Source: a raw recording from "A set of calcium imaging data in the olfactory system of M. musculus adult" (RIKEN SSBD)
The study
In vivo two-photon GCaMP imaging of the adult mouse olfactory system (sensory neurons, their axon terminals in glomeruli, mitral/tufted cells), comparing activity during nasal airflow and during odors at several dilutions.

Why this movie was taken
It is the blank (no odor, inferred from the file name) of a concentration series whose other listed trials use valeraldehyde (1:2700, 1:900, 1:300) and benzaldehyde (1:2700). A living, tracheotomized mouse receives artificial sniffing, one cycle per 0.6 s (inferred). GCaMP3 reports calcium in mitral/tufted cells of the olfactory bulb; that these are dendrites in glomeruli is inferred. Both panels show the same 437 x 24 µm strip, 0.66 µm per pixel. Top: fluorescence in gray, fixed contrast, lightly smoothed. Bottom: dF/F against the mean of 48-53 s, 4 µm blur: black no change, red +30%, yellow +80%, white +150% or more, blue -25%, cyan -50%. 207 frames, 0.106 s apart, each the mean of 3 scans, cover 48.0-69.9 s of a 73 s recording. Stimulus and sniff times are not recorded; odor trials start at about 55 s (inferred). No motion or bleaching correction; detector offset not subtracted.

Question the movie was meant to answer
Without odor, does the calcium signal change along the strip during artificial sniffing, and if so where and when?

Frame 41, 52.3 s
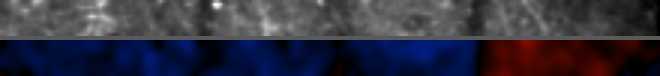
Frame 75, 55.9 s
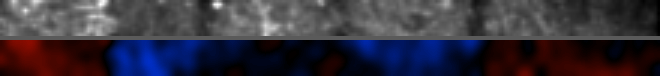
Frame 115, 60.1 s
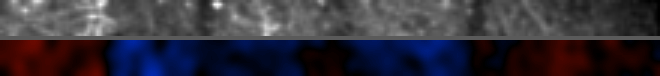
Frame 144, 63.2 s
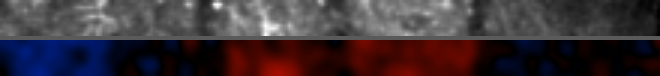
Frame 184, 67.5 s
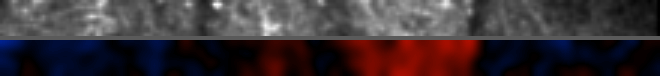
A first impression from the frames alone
A trial labelled blank holds a sustained, territory-confined response of about 7 s. Bright-end tufts rise at about 55.5 s, after a slight dip at 55.4 s, and cycle on a raised baseline to peaks of 20-24% until about 62.4 s, with a sharp edge against the next territory. The window is close to that of the odor trials (about 55.2-61.2 s), but the file name implies no odor. Such selectivity is odd for a pure valve artifact. It suggests one very sensitive glomerulus detecting trace odor in the line, or a lasting airflow change read by receptor neurons. The seven-second hold is seen; the cause is inference.

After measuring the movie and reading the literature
A "no odor" trial activates one smell territory
In the only available recording labelled "no odor", one of five patches of a mouse's smell-processing brain region brightened for about seven seconds exactly when odors were given in other trials, while its neighbours dimmed, flashed once or changed afterwards, so the blank was probably not an empty stimulus, although what reached the nose is unknown.

The cause cannot be tested here: there is one blank, and no valve, flow or vapor record. What can be tested is whether the blank contains an event, and it does.

Before 55 s the five territories cycle at about 1.66 Hz with only slow wander of their means. At about 55.5 s the bright-end territory, T1, steps up by about 22% on cycle average, keeps cycling, and falls back at about 62.3 s. It is above +10% for 6.8 s; before stimuli, across five movies, the longest was 0.53 s. Its onset step, 19.5%, compares with a maximum of 6.8% in 50 overlapping pre-stimulus windows. Shift, saturation, texture and duplicate-frame checks show no artefact that would create it. Scan averaging and smoothing cannot make a seven-second step.

The first reader's event is therefore real, with peaks of 37%, but "territory-confined" is too narrow. At onset 4 of 5 territories step beyond the null, T1 up and T2, T4 and T5 down; T3 instead gives one large transient. At offset T1, T2 and T4 step again.

What reached the nose? T1 is excited early by benzaldehyde and by valeraldehyde 1:300 and 1:900, and suppressed by 1:2700. Valeraldehyde residue is unlikely because T4, excited in all four odor trials, is not excited here. Benzaldehyde fits better across territories (r 0.92), but only through T1; without it r is 0.40, and it turns negative after offset. So the blank is not a scaled copy of either odor. Solvent, tubing odor or a very dilute residue remain candidates.

A flow step is a serious rival. T2 misses its first-sniff upswing in 5 of 5 movies, to similar depth with and without odor, and rhythm drops below its pre-stimulus range in T2, T4 and T5 during the blank. Against a broad flow change, T3 nearly keeps its rhythm and T1's grows.

I favour a weak chemical stimulus (about 0.5, inferred) over a flow or humidity step (about 0.35); both together are possible. The nearest paper opened reports clean-air excitation and suppression of tufted cells and residual-odor transients; others show glomerular sensitivity to traces and airflow effects. The probable source was not readable and may plot this trial. What remains is modest: in this mouse, this blank is not a zero-response reference for T1 and T2. Repeated blanks with and without valve switching, plus vapor and pressure traces, would decide.

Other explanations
1. Airflow, pressure, humidity or temperature step at valve switching, read by some receptor neurons: about 0.35. For: T2's first-sniff loss in 5 of 5 movies; lower rhythm in T2, T4 and T5 during the hold; the one-cycle T3 transient. Against: T3 rhythm nearly kept, T1 rhythm up, and a +20% hold in only 1 of 5 territories; a glomerulus-specific flow effect is not excluded. A combined flow and trace-odor stimulus is also possible.

2. Mislabelled trial (a real odor): about 0.07. For: odor-like pattern. Against: T4 differs from all 4 odor trials; an unlisted odor cannot be excluded.

3. Spontaneous fluctuation in T1: about 0.05. For: T1 stayed above 10% for 0.53 s once before a stimulus, and the null is short. Against: 6.8 s, and 4 of 5 territories step together.

4. Imaging artefact (motion, depth, bleaching, display): about 0.03. Against: opposite signs in neighbours, small shift, preserved texture; depth not measured directly.

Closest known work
Nearest opened: PMC6597857 (passages), artificial inhalation and two-photon imaging of mitral/tufted cells. Clean-air inhalation excited 9.5% of superficial tufted cells (22 of 231) and suppressed some; small transients after odor were attributed to incomplete clearance. Same: odor-free excitation and suppression. Left as new: a held response locked to a blank stimulus window, in one trial.

PMC9352350 (passages): glomeruli respond to pico- to nanomolar odorants; blank and solvent controls included, eductors washed against contamination. Differs: sensory inputs; the passages read describe no 7 s blank response.

PMC3027679 (passages): in rats, deodorized nasal airflow and its rate change mitral/tufted rhythm and firing. Differs: electrophysiology, imposed flow.

PMC13116878 (passages): basal glomerular activity driven partly by airflow and slightly by ambient odor. Differs: steady map, awake mice.

PMC11908152 (passages): mitral/tufted glomeruli with non-monotonic concentration responses; searched words returned only its odor-delivery method.

PMC8691435 (abstract only): clean-air pulses evoke glomerular patterns in honey bee. Differs: insect.

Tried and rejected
- My first argument that airflow drive was constant, from T3 and T4 rhythm: withdrawn, since T2, T4 and T5 (3 of 5) fall below their pre-stimulus amplitude range.
- Sniff phase: T1 shifts little in the blank (112 to 97, then 114 degrees) and its resting rhythm is too weak and variable across movies to separate odor from flow.
- Within-T1 maps: blank correlates 0.60 with Bz, 0.67 with V300, 0.64 with V900, -0.19 with V2700, so they do not identify the stimulus.
- Ordering trials by brightness to find the preceding odor: contrast scaling between files is unknown.
- One script failed on a syntax error and was rerun.

